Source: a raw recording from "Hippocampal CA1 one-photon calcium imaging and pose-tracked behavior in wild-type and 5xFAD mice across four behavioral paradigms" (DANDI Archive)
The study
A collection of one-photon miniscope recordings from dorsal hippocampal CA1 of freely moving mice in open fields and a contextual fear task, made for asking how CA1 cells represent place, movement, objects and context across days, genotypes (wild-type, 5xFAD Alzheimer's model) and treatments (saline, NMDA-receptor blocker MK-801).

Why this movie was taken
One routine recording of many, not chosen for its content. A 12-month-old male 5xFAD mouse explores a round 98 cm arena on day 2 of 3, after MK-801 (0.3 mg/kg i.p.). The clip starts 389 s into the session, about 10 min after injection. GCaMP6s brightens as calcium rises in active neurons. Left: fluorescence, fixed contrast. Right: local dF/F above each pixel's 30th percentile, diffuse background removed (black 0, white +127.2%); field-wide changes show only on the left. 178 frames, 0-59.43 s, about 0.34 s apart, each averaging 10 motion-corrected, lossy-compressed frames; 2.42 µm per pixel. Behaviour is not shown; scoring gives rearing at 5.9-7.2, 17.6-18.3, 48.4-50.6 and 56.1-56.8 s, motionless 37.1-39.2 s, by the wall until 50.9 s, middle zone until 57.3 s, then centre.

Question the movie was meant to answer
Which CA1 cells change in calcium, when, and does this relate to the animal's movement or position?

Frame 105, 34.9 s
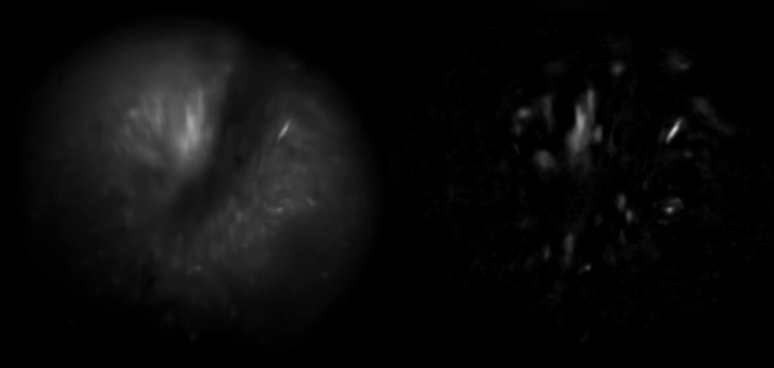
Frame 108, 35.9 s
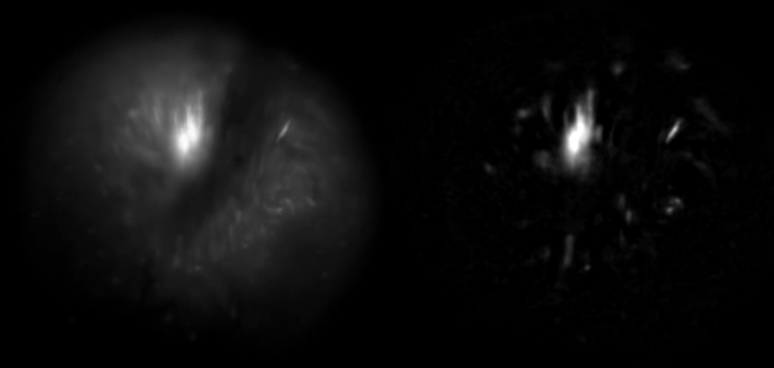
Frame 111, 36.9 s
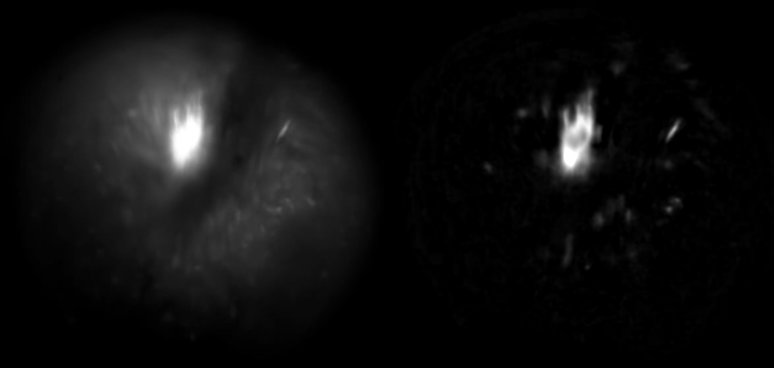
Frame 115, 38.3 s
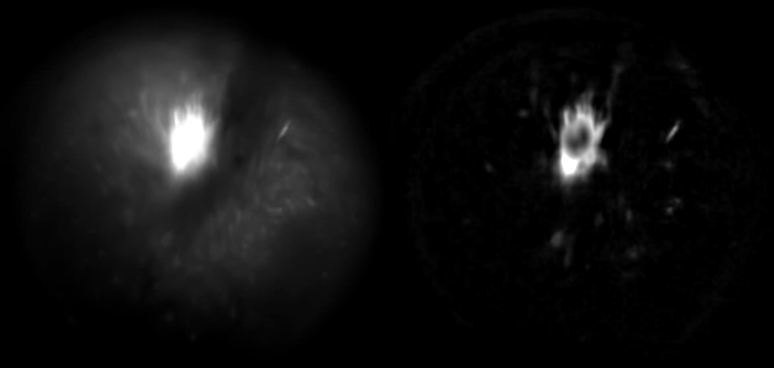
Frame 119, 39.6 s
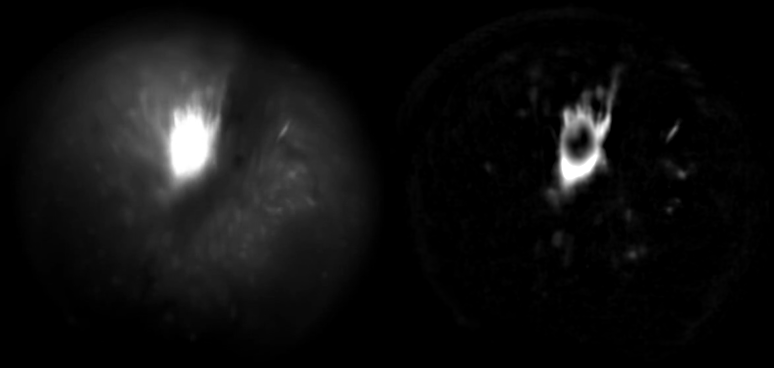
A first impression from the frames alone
Contained, slowly travelling calcium event with a seconds-long build-up and no engulfment of distant tissue. Seen: from about 34.9 s one group gains calcium for 5-6 s, clips in raw fluorescence, moves from an upper profile to a lower crescent and then an outlying lobe. It clears upper part first and band-facing flank last, while cells across the band keep switching individually. From the notes: about 200 µm across, lower edge at about 15-20 µm/s, halving in about 5 s; similar events arose beside the same band in this mouse a month earlier. Known: size and pace match calcium microwaves reported in CA1 after viral GCaMP expression [PMC11265795]. Inference: a recurrent local hotspot, most likely a microwave, with amyloid-related seizure-like discharge still open. Such an event would contaminate place-cell and activity measures if treated as ordinary firing.

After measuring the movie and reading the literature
Recurring slow calcium wave at one hippocampal spot
In one mouse, a patch of hippocampus about a fifth of a millimetre wide lights up and the calcium signal creeps across it over several seconds, and overlapping tissue did the same in an earlier recording; this looks like a known side effect of virally delivered calcium sensors, although the cause was not tested.

The cause of this event cannot be tested here: there is no electrical recording, histology or titre comparison. What follows separates what is seen from what is inferred.

Seen: a patch of tissue beside the dark band in mouse F06 brightens from about 34.6 s, reaches 194 µm equivalent diameter at 40.6 s, clips, and halves in 5-6 s. Cells across the band go on switching one by one. The spread is real. Among 4,992 pixels that never clipped, half-rise times cover 7 s, where one fixed source blurred by scatter would give 0.4 s. The lower edge moves at 14-15 µm/s at five thresholds. The order is left and top, bottom, then the flank facing the band and a small lobe. The first reader's statement that the upper part clears first is wrong for this clip: the left flank does.

Seen: the same mouse, at 11 months in another arena, has two further events. After the two views are registered (r=0.90), the large one overlaps the main event (Jaccard 0.62, 0 of 500 random placements as high) and also travels. The smaller overlaps less (0.25) and mostly stands still. So 3 events were found, 2 clearly travelling, all in 1 of 5 mice. Four other mice, two 5xFAD and two wild-type, all given MK-801, show no patch above 77 µm at 50% dF/F, against 200-220 µm in F06. Each was seen for one minute, so absence is weak evidence.

Averaging to three frames per second cannot create lags of seconds, though it would hide fast rhythm. The second session was motion-corrected separately from raw video, so the authors' correction did not produce the events.

Inferred: the best explanation is a microwave tied to dense viral indicator expression. The nearest paper describes CA1 events 200-300 µm wide moving at 5-25 µm/s, plateau-like and titre-dependent, also in amyloid mice. F06 received about 1e13 vg/mL, and both large events lie in tissue at the 96th percentile of baseline brightness, a proxy only. A focal amyloid-related discharge stays open. A kainate-linked wave is about ten times faster and fills the field. MK-801 is not required, since the other F06 session had no injection that day.

New, if the reading holds, is modest: a CAG promoter, a freely moving one-photon recording, overlapping tissue in two sessions, and one event about 10 min after MK-801. It rests on one mouse. The record mentions none of this and no source paper was found. Cell traces from this patch in F06 deserve checking before use; contamination was not measured.

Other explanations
1. Focal seizure-like discharge from amyloid-related hyperexcitability, about 18%. For: 5xFAD, recurrent focus. Against: contained, scored behaviour continues after a 2 s pause, 0 of 2 other 5xFAD mice. Fast rhythm would be averaged away, so absence of rhythm is weak. Not excluded without LFP.
2. Glial calcium wave, about 5%. For: CAG is not neuron-specific (established knowledge), slow. Against: streaked texture resembling the neurons' ordinary transients at the same site before the event; cell type unresolved.
3. Spreading depolarization, about 2%. Against: contained, halves in 5-6 s. The kainate-linked wave in CA1 travels about 1 cm/min across the field with a 31 s half-width.
4. One out-of-focus source, clipping or display artefact producing the travel, about 2%. Against: never-clipped pixels reject one fixed source in both large events. A source that itself moves in depth is not tested.
5. Ordinary place- or movement-related firing, about 2%. Against: size, saturation, ordered spread, another arena.
6. Acute MK-801 as sole cause, about 1%. Against: the other F06 session had no injection that day and 0 of 4 other MK-801 mice show it.

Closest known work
PMC11265795 (opened), nearest: CA1 microwaves after AAV indicators. Same: confined, near-equal diameter, same speed range, plateau, same order of titre, also in an amyloid mouse. Differs: synapsin promoter, two-photon; passages read do not address CAG, acute NMDA-receptor block, or return to one mapped site across sessions. Their LFP attempt found no clear signature, without simultaneous imaging.
PMC4770289 (opened): kainate waves in freely moving CA1; about ten times faster, whole field.
PMC10998915 (opened): GCaMP6s in dentate gyrus causes seizures; serotype and promoter matter; no confined wave in passages read.
PMC12405281 (opened): 5xFAD miniscope with LFP; no such wave in passages read.
PMC11592077 (found, not opened): MK-801 with CA1 imaging in an open field.

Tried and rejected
Counted against the reading: the smaller F06 event is mostly standing and only partly overlaps; the upper part does not clear first in the main clip; the early speed depends on threshold; 0 of 4 other mice.
Rejected: single fixed-shape source. Field drift: field median outside the event moves a few grey levels only.
Not claimed: link with speed (far-cell activity r=0.19); link with the motionless bout at 37.1-39.2 s (n=1); silencing of other cells (far activity is low at 38-40 s but also low at other times); a faint late arc at 55-59 s.
Raw-data handling: averaging 10 frames (0.34 s) cannot create lags of seconds but hides fast rhythm. The large events are seen in the left raw panel, and the second comes from raw video with a separate motion correction, so neither the right-panel processing nor the authors' correction made them. One-minute excerpts of longer sessions mean that absence in other mice is weak and no rate can be given.
A check failed on formatting and was rerun as a check.

